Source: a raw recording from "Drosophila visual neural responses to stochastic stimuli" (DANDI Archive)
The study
The authors image neurons of the motion-detection circuit in the optic lobe of living fruit flies viewing visual stimuli. They alter ion channel expression in single cell types to ask how the timing of inputs to the direction-selective T4 (light edges) and T5 (dark edges) cells relates to the speed tuning of motion detection. Mi1 is an excitatory input to T4.

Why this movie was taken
It is one recording of many, from flies with different manipulations of Mi1; it was not chosen for what it shows and may be uneventful. This female carries RNAi against a nicotinic acetylcholine receptor in Mi1. Mi1 neurons express GCaMP6f (brighter when calcium rises), filmed by two-photon microscopy (930 nm). One grey fluorescence panel, 195 frames, 0 to 59.69 s, about 0.31 s apart. Each frame averages 4 raw frames (4345-5124 of 11576), so faster changes are blurred; timing assumes 13 Hz (the series header says 3 Hz, taken as an error). Stored frames appear already motion-corrected, so black margins and jumps may occur. Slight smoothing, fixed contrast, 2x enlargement; scale not recorded; orientation may be rotated or mirrored. Stimulus and its times are not stored; horizontal stripes or uniform flicker are probably stray stimulus light.

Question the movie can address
Does the fluorescence of the labelled Mi1 structures change during this minute and, if so, where and when?

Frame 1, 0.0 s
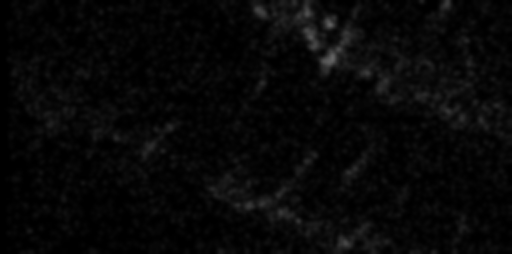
Mi1 neurons are medulla cells of the fly's ON pathway, one per visual column. From other work, each sends a neurite through the medulla with arbors at separate depths, around M1, M5 and M9-10. Brightening reduces glutamate release from L1, which relieves inhibition through a glutamate-gated chloride channel, so Mi1 depolarises, calcium enters and its terminals release acetylcholine onto T4 dendrites in M10. Mi1 also receives cholinergic input, from L5 for example. Here RNAi targets one nicotinic receptor in Mi1 itself, which should weaken part of that excitation and might alter response size or timing, while Mi1's own transmitter could still act on T4. GCaMP6f reports calcium, an indirect and slower readout of voltage.

At the start, the labelled arbors form two dim, patchy bands, with a few thin oblique processes between them that are probably Mi1 neurites running along columns. The bands are probably two arbor layers, but without orientation I cannot say which is M9-10. A V-shaped cluster on one band is brightest, which could mean higher calcium, more indicator or better focus. Most structures barely exceed noise, consistent with low resting calcium, though weak expression would look the same. One frame cannot show a response.

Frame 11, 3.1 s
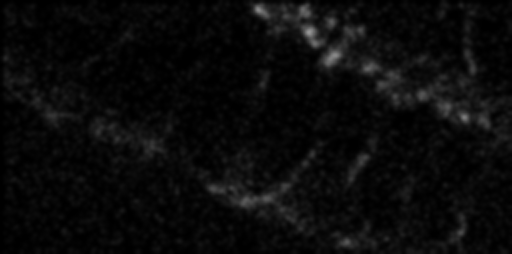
Mi1 calcium probably rises across many columns at once. After a dip at 0.6 s and little net change up to about 2.2 s, both arbor bands and several neurites between them are brighter by 2.5 s, and they stay bright at 3.1 s. The gain is clearest along the band with the V-shaped cluster, where separate spots, perhaps individual columns' arbors, now stand out well beyond the cluster. The dark space between processes does not brighten, which argues against stray stimulus light.

A shared rise in arbors and neurites would fit depolarisation spreading through each Mi1 cell and opening voltage-gated calcium channels, perhaps after a brightening over much of the visual field. If so, the RNAi has not silenced these cells, as glutamatergic disinhibition from L1 would predict, but without a control its effect on response size cannot be judged. A small focus shift remains a rival explanation: one limb of the V breaks up and some neurites sharpen as the signal grows.

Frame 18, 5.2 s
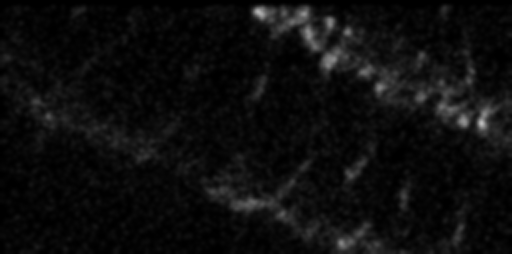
Mi1 calcium probably keeps climbing after the shared rise instead of levelling off. From 3.1 to 5.2 s the V-shaped cluster gains about a quarter and the compact arbors at the far end of the brighter band about 60%. The dimmer band gains little along most of its length, but the spot at its far end nearly doubles. Continued depolarisation could let calcium build up in this way, with GCaMP6f adding some lag.

In other flies, Mi1 answers a 5 s full-field flash with a transient that decays to a plateau within 2 s (PMC6845231), so a slow climb is not the usual response to a simple light step. The stimulus, the receptor RNAi or slow movement into focus could each account for it. Neighbouring spots and neurites do change outline between frames, which favours some movement.

A thin process bends into the brighter band from its outer side. If it belongs to Mi1, this band is probably not the innermost arbor, since Mi1 neurites normally end in M9-10; the dimmer band is then the better candidate for the T4-contacting layer.

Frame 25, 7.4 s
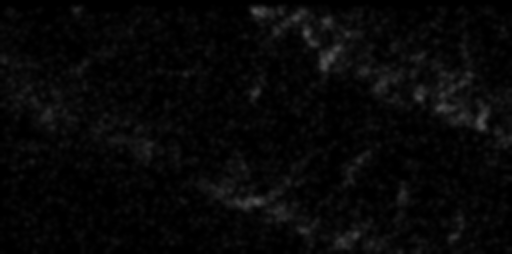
Mi1 calcium probably falls across many columns at once at the end of this interval. Both arbor bands and the neurites between them stay bright until 7.1 s, then dim together by 7.4 s, about 5 s after their shared rise. The V-shaped cluster and several neurites keep recognisable outlines as they fade, so a focus shift alone explains this less well, though a brief axial movement or a drop in excitation light could still contribute.

If the fall is physiological, light probably decreased over much of the visual field: L1 would release more glutamate, reopen chloride channels on Mi1 and end the calcium entry. GCaMP6f decays within a few hundred milliseconds in many neurons, so a drop this fast is possible, and it weakens the idea that slow clearance sustained the signal.

The compact arbors at the far end of the brighter band dim and recover between 5.5 and 7.1 s, so their earlier gain was not a steady local rise.

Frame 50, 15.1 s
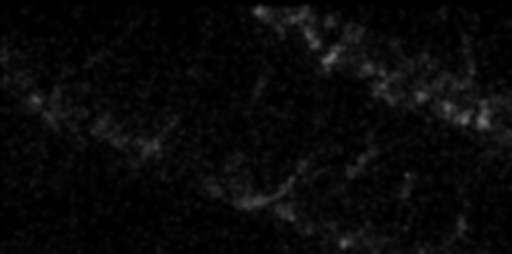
Mi1 calcium probably rises across many columns a second time, between 12.6 and 13.8 s. Both arbor bands and the neurites between them brighten together, most strongly in the compact arbors at the far end of the brighter band, then partly fade by 15.1 s. Those arbors keep nearly the same spacing at 12.6 and 13.8 s while gaining signal, so calcium entry explains this rise better than a focus shift, and the space between neurites stays dark.

The second rise comes about 11 s after the first, following mostly low signal from 7.4 s. That would fit repeated widespread ON stimulation, but two rises do not establish a rhythm.

The low phase is not clean: parts of the dimmer band brighten at 9.8 s as arbor outlines shift, so movement probably contributes. At 9.8-11.1 s a curved process joins a compact arbor from the brighter band's outer side, supporting the view that this band is not the innermost layer.

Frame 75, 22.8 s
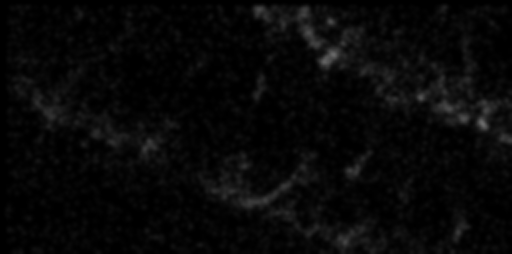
Mi1 calcium probably falls in both arbor layers about 5 s after the second rise began, then starts to rise again. Signal dips at 16.3-16.6 s and peaks in every labelled structure at 16.9 s, then declines to a shared low by 18.8 s. The first raised phase also lasted about 5 s, so waning ON drive on a similar schedule could explain this fall.

From about 21.2 to 22.8 s the compact arbors and the middle of the dimmer band regain about half, and the V-shaped cluster a smaller amount. The recovery comes about 10 s after the second rise and 20 s after the first. It is gradual and weak, but its timing and its presence in both layers favour renewed depolarisation and a third response.

Movement is probably superimposed. The dip at 16.6 s and the peak at 16.9 s are single-frame changes shared by everything in the plane, and neurites blur at 20.3 s and sharpen again afterwards, as tissue leaving and re-entering focus would do.

A neurite from between the bands repeatedly appears to curve into the dimmer band and run along it. This would fit a Mi1 process spreading within an arbor layer, perhaps M9-10, but does not identify that layer.

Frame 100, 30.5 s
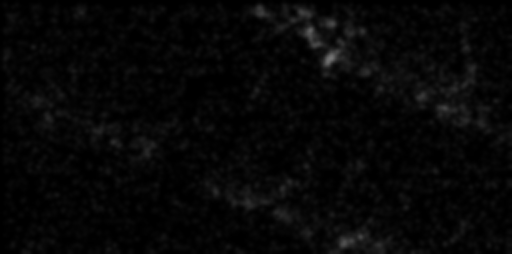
Mi1 calcium probably peaks late in the third raised phase and then falls abruptly in both layers. After dips at 24.3 and 25.8-26.2 s, both arbor bands and several neurites brighten together at 26.5 s. The dimmer band's middle and its entering neurite then reach their highest signal so far at 27.1-27.7 s with recognisable outlines, so depolarisation explains the gain better than movement alone. By 28.3 s the V-shaped cluster has lost about half its signal, and the dimmer band's middle and the compact arbors more than half. This fall comes about 20 s after the first one at 7.4 s, as ON drive ending once every 10 s or so would predict.

The V-shaped cluster partly recovers by 28.6 s, while the compact arbors and the dimmer band's middle stay low to 30.5 s. The end spot of the dimmer band does the opposite and stays bright at 28.6-30.2 s. Its column may view a part of the scene with different timing, or it may have come into better focus.

The entering neurite meets the dimmer band and appears to spread along it both ways, with no process visible to continue it beyond, as a terminal M9-10 arbor would.

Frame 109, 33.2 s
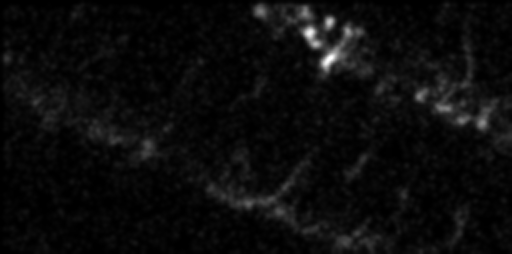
Mi1 calcium probably rises a fourth time from 32.3 s, in both arbor layers. By 33.2 s the V-shaped cluster and the compact arbors have roughly doubled over their level of the previous two seconds. The dimmer band and its entering neurite gain about half, and the V's main arbors keep their places from 32.6 to 33.2 s. Depolarisation across many columns, with L1's inhibition relieved by renewed ON drive, would explain this. The V's second limb also sharpens, so better focus may inflate its gain.

The rise comes about 30 s after the first, close to 20 s after the second and 10 s after the recovery near 22 s. A stimulus that repeats about every 10 s fits these times.

The end spot of the dimmer band changes the other way: it is bright until 31.4 s and has lost half its signal by 32.0-32.3 s, just as the other arbors rise. Its column may receive ON drive at a different time, or be held down by an inhibitory surround, though a shift in focus is still possible.

The brief reappearance of neurites at 30.8 s and their blurring at 32.0 s look more like movement superimposed on the low phase.

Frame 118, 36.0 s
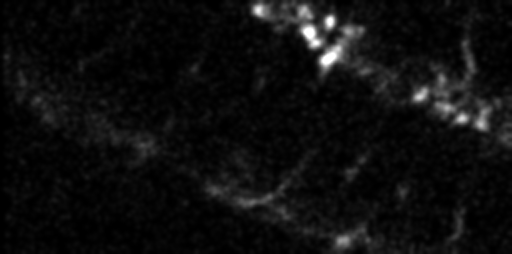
Mi1 calcium probably stays raised after the fourth rise and climbs further in the brighter band by 36.0 s. The V-shaped cluster gains nearly half between 33.5 and 36.0 s with its main arbors in place, and the compact arbors rise by more than three quarters, so the gain at 33.2 s was not a momentary focus flicker. Continued or renewed ON drive could sustain calcium entry this way. Some of the V is at the display limit by 36.0 s, so its true climb may be larger.

The middle of the dimmer band is strongest at 34.2 s, fades by 34.8 s and regains most of its signal by 35.7 s. The low at 34.8 s is shared: the V, the compact arbors and the neurites all dip in that one frame and return in the next. A change common to the whole plane, and so brief, is more likely a slight movement than a pause in excitation.

The dimmer band thus stays raised too but does not share the extra climb. Mi1 arbors of one cell should share much of their depolarisation, so this probably reflects focus or a plane cutting different cells in the two layers, though local calcium handling could differ. I would not count the late climb as a separate response.

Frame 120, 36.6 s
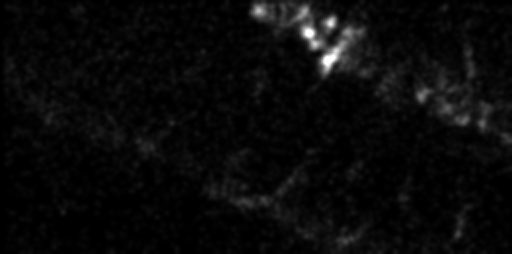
Mi1 signal falls unevenly here, so movement explains it at least as well as a loss of calcium, and I would not end the fourth response yet. From 36.0 to 36.6 s the compact arbors at the far end of the brighter band lose about half their signal while holding nearly the same positions, and the dimmer band's middle loses about 40%. The V-shaped cluster falls only about 14%, all of it by 36.3 s, and holds its level at 36.6 s. If widespread light were decreasing and L1's glutamate returning, the V should fall as well.

The V's brightest arbors are near the display limit, which could hide part of a drop. Its lower arbor also lengthens, and a thin process appears at its tip, pointing toward the dimmer band. Tissue tilting or sliding slightly through the plane could do this while taking the other structures out of focus.

At 36.3 s the outer process bends and a branch reaches toward a compact arbor, consistent with a Mi1 neurite supplying this layer from outside. That again favours the dimmer band as the inner one.

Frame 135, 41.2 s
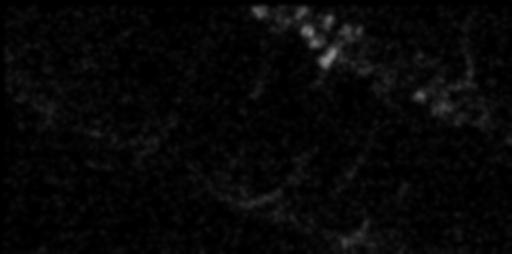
Mi1 calcium probably falls in both layers in this interval, first and most clearly in the dimmer band. The dimmer band's middle and its entering neurite brighten for one frame at 36.9 s, then lose about half their signal by 37.5-38.5 s. The outermost compact arbors nearly vanish by 38.8 s. The V-shaped cluster starts to fall by 38.2 s and declines in uneven steps to about 40% of its earlier level at 41.2 s. The fall begins about 5 s after the fourth rise and 10 s after the previous fall, which fits ON drive ending on a regular schedule and L1's inhibition returning. The slow tail in the V is longer than GCaMP6f decay requires, so its calcium may clear slowly or its focus drift.

The end spot of the dimmer band again goes the opposite way, reaching its peak at 37.8 s and staying strong at most times until 40.6 s.

The compact arbors nearer the V rise at 38.8 s, drop at 39.7 s, rise at 40.6 s and drop again, and the V and the end spot follow. Shared changes this brief are probably movement, or stray fluctuations in excitation, on top of the low phase.

The entering neurite can still be traced at 41.2 s, but much more faintly than at 36.9 s.

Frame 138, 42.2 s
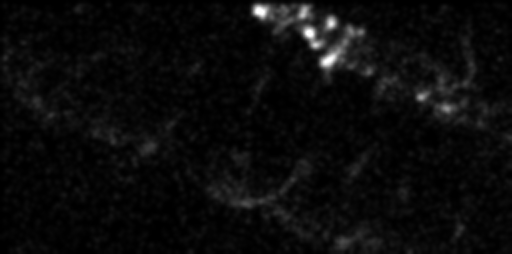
Mi1 calcium probably rises a fifth time, between 41.5 and 42.2 s, close to 10 s after the fourth rise. The V-shaped cluster more than doubles with its main arbors nearly in place, the dimmer band's middle and its entering neurite nearly double, and the compact arbors gain about two thirds. Depolarisation across many columns, with L1's inhibition relieved by renewed ON drive, would explain a climb over two or three frames in both layers. The dimmer band gains less in absolute terms because it starts dimmer, so no separate calcium handling need be assumed.

Movement contributes: at 41.5 s arbors and neurites are blurred compared with 41.2 s, although the V's signal hardly changes between them. The low before this rise was not brief. The dimmer band had been low since about 38 s and the V was fading for most of that time, which fits a pause in ON drive lasting about 5 s.

A thin process again leaves the V's lower arbor toward the dimmer band, probably a Mi1 neurite continuing inward.

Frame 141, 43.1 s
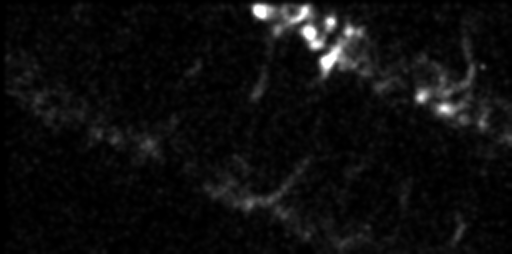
Mi1 calcium probably keeps climbing after the fifth rise. From 42.2 to 43.1 s the V-shaped cluster gains a further 45% or so and the compact arbors nearly double, with a slight waver at 42.8 s, while the main arbors hold their places. Continued ON drive, keeping Mi1 depolarised and its calcium channels open, could build calcium this way, with GCaMP6f lagging behind. Part of the V is at the display limit by 43.1 s, so its true climb is larger than it appears.

The dimmer band sags slightly at 42.5 s and is a little brighter than before by 43.1 s, as is its entering neurite. It therefore stays raised, but gains far less than the brighter band. One neurite between the bands disappears while another sharpens, so slight movement probably adds to the brighter band's gain.

The newly clear neurite leaves a small arbor in the V-shaped cluster and runs part of the way toward the dimmer band. This fits Mi1 cells continuing inward from the brighter layer, although the process is not traceable all the way across.

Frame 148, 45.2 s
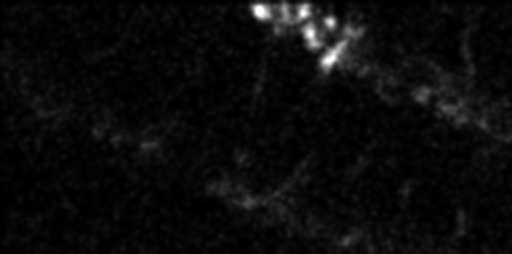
Mi1 calcium probably declines in the compact arbors at the far end of the brighter band after 43.1 s, while the V-shaped cluster stays strong until 44.9 s. The compact arbors lose signal unevenly, in nearly the same places: they dip at 43.7 s, partly recover at 44.0-44.3 s and then fall again. Waning ON drive in those columns could let calcium clear there first, but so uneven a course also suits slight movement. Near-limit brightness could hide a similar decline in the V.

The last drop, between 44.9 and 45.2 s, is shared: the V, compact arbors and dimmer band all weaken. Renewed inhibition from L1 would fit, but the V's upper arbors change outline and neurites blur in that single frame, so movement explains it at least as well. The raised phase is only about 3 s old, shorter than the earlier ones, and I would not yet call it over.

At 43.7 s a second oblique neurite meets the dimmer band, well away from the familiar entering one, as expected if neighbouring Mi1 cells each supply this layer.

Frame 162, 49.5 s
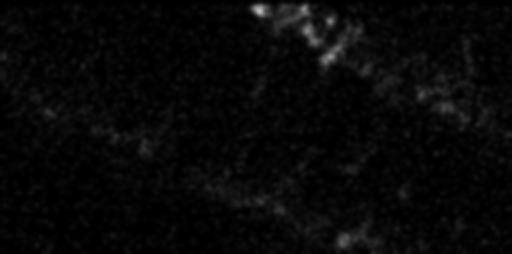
Mi1 calcium probably falls first in the dimmer band, near 47.4-48.3 s, about 5 s after the fifth rise, and then in the brighter band. The dimmer band's middle loses half its signal and its entering neurite even more between 47.1 and 48.3 s. The outermost compact arbors also fade. This is about 10 s after the previous such fall, as expected if ON drive stops on a regular schedule and L1's glutamate again closes Mi1's calcium channels.

The V-shaped cluster stays high to 48.0 s, drops at 48.3-48.6 s, partly recovers at 48.9 s and reaches less than half its 48.0 s level by 49.5 s without losing its arrangement. Its later fall could mean slower calcium clearance, but its recovery at 48.9 s suggests that movement is mixed in.

The end spot of the dimmer band moves the opposite way, peaking at 48.0 s while the rest of its layer dims. Because the same opposition came with the fall near 38 s, this is probably a column with different timing, or a focus change tied to the stimulus.

At 47.4 s the outer process curves into the compact arbors, again fitting supply from outside.

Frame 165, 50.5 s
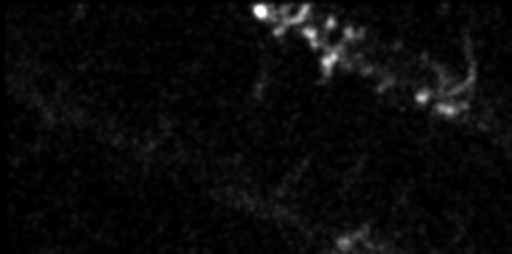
Mi1 signal returns quickly in the brighter band, mostly within one frame (49.5 to 49.8 s), but I would not count this as a new response. The V-shaped cluster climbs back only to about three quarters of its 48.0 s level. The compact arbors more than double, nearly in place, and both stay bright to 50.5 s. The step comes about 8 s after the fifth rise, off the schedule of about 10 s that the earlier rises suggest.

The dimmer band argues against renewed widespread depolarisation. Its middle and its entering neurite stay low throughout, although arbors of the same Mi1 cell should share much of any depolarisation; only the end spot gains. The outermost compact arbors, which brightened in the earlier raised phases, stay faint too.

Movement is therefore the likelier cause of the step: tissue that was out of focus at 49.5 s has returned. One limb of the V breaks into separate spots, and the outer process sharpens into a curve reaching the compact arbors, as a change of plane would produce. The high signal that remains in the V could still mean calcium that has not yet cleared.

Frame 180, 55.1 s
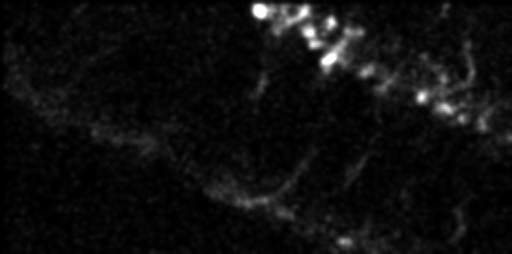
Mi1 calcium probably rises a sixth time at 52.0-52.9 s, about 10 s after the fifth. From a shared low at 51.7 s the V-shaped cluster gains about 80% by 52.9 s and the compact arbors double. Over the same second the dimmer band's middle and its entering neurite gain more than half. Widespread ON drive relieving L1's inhibition would depolarise both layers together like this. The end spot of the dimmer band falls to about half between 51.4 and 52.6 s, again opposite to the rest.

Signal then sags to a low at 54.2 s and climbs to a stronger peak at 55.1 s in every structure, including the end spot. Arbors blur at the low and are compact at 55.1 s, when several neurites also sharpen. That dip is therefore probably tissue leaving and re-entering focus within one raised phase, although a flicker in the drive could add to it.

At 55.1 s the dimmer band is traceable as a nearly continuous layer met by separate oblique neurites, which fits neighbouring Mi1 cells supplying one shared arbor layer.

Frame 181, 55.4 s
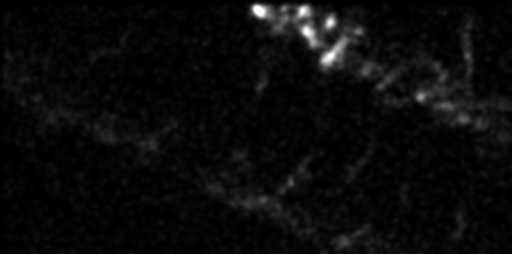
Mi1 signal falls in both arbor layers within this single frame, but tissue movement probably explains much of it, so I would not end the sixth response here. The compact arbors at the far end of the brighter band lose about half their signal while keeping nearly the same spacing, and the dimmer band, about a third weaker, breaks from a nearly continuous layer into faint patches. The V-shaped cluster dims by about a fifth, although its brightest arbors may hide some loss at the display limit.

A shared fall could come from renewed glutamatergic inhibition of Mi1 by L1, and GCaMP6f can lose much of its signal in about 0.3 s. However, it comes only about 3 s after this response began, whereas earlier raised phases lasted about 5 s. The outer process also changes from a curve to a longer, straighter line, the V's lower arbor loses most of the crosspiece at its tip, and a short process appears beside the dimmer band. Calcium clearance would not redraw neurites this way. The plane at 55.1 s was therefore probably a favourable one, which exaggerated the peak there.

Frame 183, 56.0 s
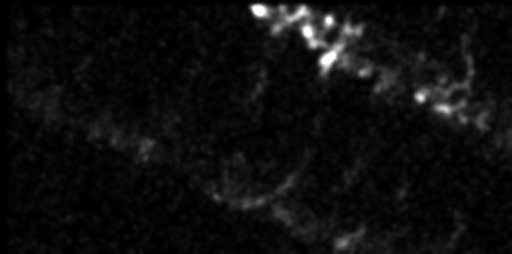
Mi1 calcium probably stays raised in both layers, and the dip at 55.4 s looks increasingly like tissue briefly leaving focus. Mi1 arbors change little in strength from 55.4 to 55.7 s. By 56.0 s the compact arbors at the far end regain about half, and the V-shaped cluster about a fifth, in nearly the same places. The dimmer band and its entering neurite regain about 40%, so the recovery is shared by the whole plane. Continued ON drive could keep these cells depolarised, and a fresh burst of calcium entry could add to the gain.

Movement is at least as good an explanation for the step itself. The outer process returns from a straight line to a curve reaching the compact arbors, the V's upper arbors become joined by a fine link, and its lower arbor regains a tail. I would not count a new rise.

The entering neurite thins into a smooth curve continuous with the dimmer band, which again fits a Mi1 neurite turning to spread within a terminal layer.

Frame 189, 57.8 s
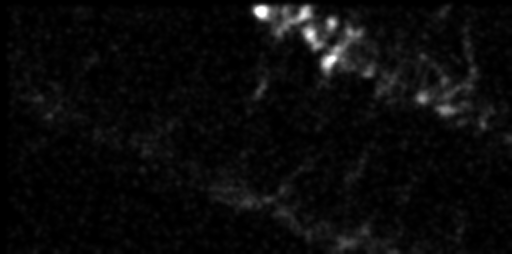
Mi1 calcium probably falls in both arbor layers toward 57.8 s, about 5 s after the sixth rise. The dimmer band goes first: its entering neurite loses about 40% in one frame, from 56.9 to 57.2 s, and the layer's middle fades by 57.5 s. The outermost compact arbors weaken too. The V-shaped cluster drifts down only slightly to 57.5 s, then weakens in place. The same delay followed the fall near 48 s, so waning ON drive may be followed by slower calcium clearance in the V, although a difference in focus between the layers could mimic it.

The end spot of the dimmer band keeps its signal while the rest of its layer fades, as in earlier low phases.

Focus explains part of the change. The compact arbors at the far end weaken at 56.6 s, recover at 56.9 s and soften into a fine mesh by 57.8 s. Yet at 56.3 and 57.8 s the entering neurite meets its layer in a similar fork, and a short neurite inward of the V is visible in both, so those planes are probably close. The lower signal at the later time therefore favours less calcium, though not conclusively.

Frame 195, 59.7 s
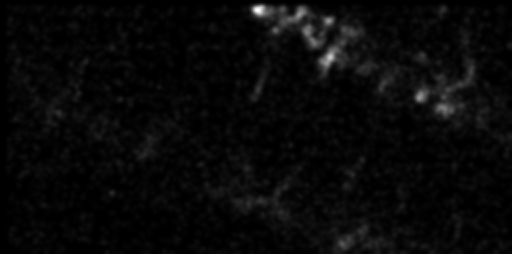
Mi1 calcium probably stays low in the dimmer band and falls further in the brighter one to the end. The V-shaped cluster recovers slightly at 58.5-58.8 s, then loses about 40% over three successive frames while keeping its arrangement. The middle of the dimmer band is already low and changes little, but its end spot flares at 58.5-58.8 s and then fades. Waning ON drive, with L1's glutamate returning and GCaMP6f following with some lag, fits the loss in the V.

Focus does not explain all of it. The entering neurite meets its layer in a similar fork at 57.8 and 59.7 s, and the short neurite inward of the V is at least traceable at the end, yet the V is much dimmer. Some V arbors do change outline, so movement contributes.

Over the minute, most Mi1 structures in both layers brighten and dim about every 10 s, with raised phases beginning near 2, 12, 22, 32, 42 and 52 s and each lasting about 5 s. Such regularity points to repeated ON and OFF light, and the RNAi has probably not silenced these cells. The slow gain of the V across the minute is separate and could be focus drift. Without stimulus times or controls, the RNAi's effect on response size or timing remains unknown.

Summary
Mi1 cells carry brightness signals through the medulla to T4. From other work, light reduces L1's glutamate release and lifts chloride-channel inhibition of Mi1, though parallel GABA-dependent routes also contribute and losing the glutamate channel in Mi1 alone does not abolish its ON responses (PMC6845231). Here GCaMP6f shows two Mi1 arbor layers joined by oblique neurites. The dimmer layer, where an entering neurite spreads out, is probably the inner, T4-contacting M9-10, but this is inferred from shape.

Signal in both layers rises and falls about every 10 s. Raised phases begin near 2, 12, 22, 32, 42 and 52 s and last about 5 s each; the third is weak until 26.5 s. On average the raised phase is about 1.3-1.4 times the low phase in both layers. The spot at the far end of the dimmer layer is the exception, tending to be bright when the rest is low. On top of this, the V-shaped cluster gains slowly, its low-phase level growing about fourfold between 10 and 50 s. Brief dips shared by the whole plane, as at 34.8 and 54.2 s, are probably movement.

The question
Largely answered for where and when. Mi1 fluorescence clearly changes, and the best evidence for calcium is the repeated 10 s cycle: structures keep their positions between raised and low phases, both layers take part, and the tissue outside the layers does not change. The clearest steps are the rise at 2.5 s, the fall at 7.4 s, the rises from 32.3 and 41.5 s and the falls near 28, 37.5 and 47.5 s. Repeated full-field light and dark of about 5 s each would fit; Mi1 normally answers such flashes with a transient and a plateau (PMC6845231). A fly with a different manipulation, slowpoke RNAi, also fluctuates at about 10 s, which supports a shared stimulus.

How much of the slow gain in the V is calcium and how much focus cannot be settled without a calcium-insensitive marker. Without stimulus times or a fly without the RNAi, the movie cannot show what the receptor RNAi does.

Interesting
1. The end spot of the dimmer layer runs roughly opposite to the other arbors from about 28 s on, brightening as they fall and fading as they rise. Its column could see the stimulus at a different time, or be suppressed by an inhibitory surround; focus shifting with the stimulus is the rival. Confidence in the opposition is moderate, in any cause low. Mapping that column's receptive field would test it.

2. The V-shaped cluster outgrows its neighbours. It ends far brighter than it began, yet the arbors beside it in the same layer never clearly exceed their first peak until about 55 s, and the dimmer layer's low-phase level does not rise. Slow focal drift is likelier than a calcium change confined to those columns. Confidence in compartmentalisation is low. Volumetric imaging with a calcium-insensitive red marker would decide.

3. In the later cycles the dimmer layer falls before the V, by up to about a second near 38, 48 and 57 s. Calcium could clear faster in the presumed terminals than in the outer arbors, which would sharpen the timing of input to T4. Differences in focus could also produce it. Confidence is low. Averaging many stimulus-aligned cycles at the full frame rate would test it.

